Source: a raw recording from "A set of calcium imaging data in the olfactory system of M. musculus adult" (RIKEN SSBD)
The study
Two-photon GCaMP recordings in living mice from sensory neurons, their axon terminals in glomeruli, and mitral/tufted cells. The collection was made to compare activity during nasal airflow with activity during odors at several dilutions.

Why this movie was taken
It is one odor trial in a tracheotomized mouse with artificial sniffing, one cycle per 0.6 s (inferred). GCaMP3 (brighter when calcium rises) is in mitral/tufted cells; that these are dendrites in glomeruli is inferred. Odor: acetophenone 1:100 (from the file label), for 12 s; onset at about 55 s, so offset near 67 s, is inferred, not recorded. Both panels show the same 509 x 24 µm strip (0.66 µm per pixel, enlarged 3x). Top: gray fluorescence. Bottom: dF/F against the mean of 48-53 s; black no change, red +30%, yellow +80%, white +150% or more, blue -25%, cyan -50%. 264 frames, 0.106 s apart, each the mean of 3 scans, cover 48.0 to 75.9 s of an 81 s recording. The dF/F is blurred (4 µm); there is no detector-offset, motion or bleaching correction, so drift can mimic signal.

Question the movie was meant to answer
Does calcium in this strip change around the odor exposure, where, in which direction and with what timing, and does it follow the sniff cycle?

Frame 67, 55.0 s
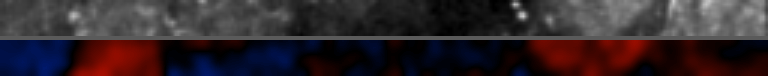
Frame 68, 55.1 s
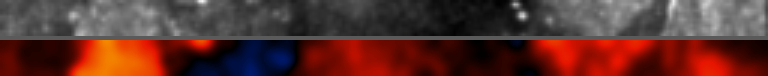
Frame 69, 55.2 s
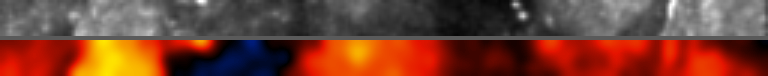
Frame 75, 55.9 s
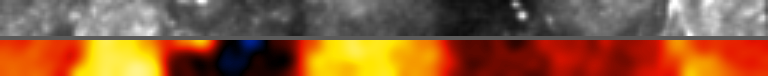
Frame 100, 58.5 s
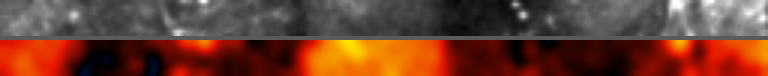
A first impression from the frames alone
One glomerulus goes from the strongest excitation to lasting suppression and loses its airflow pulse. Seen: this tuft is the strongest responder (about 94% at 55.7 s). It steps down with each sniff to baseline by 58.5 s, sits 12-17% below baseline during the plateau, and stays about 20% down without a pulse almost 9 s past the inferred offset. Its borders stay sharp and its neighbours keep or regain sniff pulses. My earlier comparison found the same sequence in three further trials of this field. Established: sensory adaptation, presynaptic inhibition and intraglomerular inhibition can all reduce mitral/tufted activity. Inference: odor overdrive may silence this receptor's sensory axons, including their airflow response, so the drop would be lost tonic drive rather than active inhibition.

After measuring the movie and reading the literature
Strong odor response leaves one glomerulus quiet
In four of four repeats in one field of view, the mouse smell-relay glomerulus that reacted most strongly to acetophenone faded within about four seconds, fell below its resting level, and showed no detectable rhythm with the air puffs until recording excerpts ended almost nine seconds after the odor.

The cause is untested: these files hold no presynaptic signal, drug, no-odor trial or recording after 75.9 s. What follows is about one glomerulus in four of four trials, presumably from one animal.

Mitral and tufted cell tufts in this strip pulse weakly with each artificial sniff even without odor. This tuft is the strongest responder to acetophenone: fluorescence roughly doubles within a second, falls in steps and crosses baseline near 59 s while odor still flows. It sits 9-14% below baseline, then 16-21% below after odor, nearly flat until the excerpt stops 8.9 seconds later. Every core tile shows this in every trial, 80 of 80.

The fluctuations change too. The core pulse is 1.4-3.7% in 12 of 12 pre-odor windows and 0.1-0.7% in 12 of 12 later ones; half a pulse, added artificially, would have been detected in all four trials. Airflow continues, because neighbouring regions still pulse. Drift is below 0.6 µm, starting fluorescence is equal in all four trials, and averaging and blur are the same before and after odor, so display processing does not explain it.

Several measurements narrow the story. The tuft is not unique: two other regions, one with a tiny pulse to begin with, also end near noise. Neighbours are not spared: the outer end and the next stretch lose about 40-80% of their pulse and only one of eight region-trials recovers fully by 75.6 s. The small plateau pulse is largely explained by neighbour light, though it is flat across the core, so a weak remnant is possible. Peak size does not predict the later level across the seven regions (rho -0.29, p 0.53), so overdrive is not a demonstrated rule.

The best explanation, about 60%, is that the glomerulus lost its excitatory drive, at the receptor neurons or their terminals. This agrees with work showing that suppressed mitral/tufted calcium usually accompanies suppressed glutamate and that long-odor habituation is peripheral. Against it, silencing of overdriven receptor neurons is documented mainly without OMP, and glutamate-receptor block has removed suppressive responses, which favours active inhibition as the main rival (27%). Presynaptic or glutamate imaging in the same tuft would decide.

The likely source paper could not be opened, so the traces may be plotted there. The nearest paper opened, PMC8059884, has adaptation, suppression and weaker sniff coupling, scored to 0.5 s after odor. What remains is the almost nine-second low state without the clean-air pulse: a new case of a known kind.

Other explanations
Percentages are exclusive and, with the 60% above, sum to 100.
1. Active postsynaptic inhibition (intraglomerular, lateral or granule), 27%. For: lowers calcium and can hide a pulse; glutamate-receptor block removed suppressive M/T responses; the adjacent stretch rises (half-rise 57.8-58.5 s) shortly after the tuft falls (half-decay 57.0-57.4 s), so interglomerular interaction is plausible. Against: must hold steady almost 9 s after odor while two neighbours partly recover.
2. Mitral/tufted-intrinsic after-hyperpolarisation or calcium-pump undershoot, 8%. For: follows the largest peak. Against: region 310-430 reached about 80%, stayed active 12 s and returned with almost no undershoot.
3. Artefact (bleaching, focus, motion, offset), 3%. Against: drift under 0.6 µm, glomerulus-shaped edges, steady dots, the same starting F0 each trial, and loss of pulse as well as brightness. Not tested: a calcium-insensitive label.
4. Something else, 2%.
Residual odor in the nose acting on this receptor is a version of the main explanation, not counted separately. Against it, the other odor-driven regions end sharply at 67 s.

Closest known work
Nearest: PMC8059884 (opened): glutamate plus calcium imaging on mouse M/T tufts. Same: adapting and biphasic responses, less inhalation coupling at high concentration, suppression usually shared by glutamate. Differs: 2-4 s odors, suppression scored only to 0.5 s after offset. Left as new in the passages read: an almost 9 s post-odor low state with loss of the clean-air pulse in the strongest responder.
PMC4585128 (opened): 30 s odor reduces later glomerular odor responses for minutes, of peripheral origin. Differs: tests later odor responses, not resting calcium or airflow pulse.
PMC7198493 (opened): depolarisation-induced silencing of receptor neurons, chiefly without OMP; odor trains take firing below basal. Differs: knockout receptor neurons, not wild-type M/T tufts.
PMC13116878 (opened): basal glomerular activity driven partly by airflow. Same: a resting level that can fall. Differs: no such odor-induced loss in the passages read.
PMC8578712 (opened): GABA-B block changes input gain; APV+NBQX removed M/T suppressive responses, favouring a circuit contribution.
PMC8369031 (opened): review of adaptation; cites Lecoq 2009 on peripheral adaptation at high concentration (not opened).

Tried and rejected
Second, deeper suppression at odor offset: probably removal of neighbour light, since the step is larger at the tuft's edges and a dim gap shows a similar one (-0.06), but the flat core step (0.045-0.05) leaves a real remnant possible. Airflow stopping after odor: rejected. Bleaching or drift: rejected. Uniqueness of this tuft: rejected; 570-650 and 310-430 also end near noise. Stronger peak predicts deeper later level: not supported across seven regions (rho -0.29, p 0.53). Missed pulse for lack of sensitivity: rejected down to half the pre-odor pulse by injection. Exponential time constant: not used, since its fitted floor (-0.31 to -0.45) is below the measured one. A causal link between the tuft's fall and the neighbour's rise: left open; delays do not covary clearly over four trials.

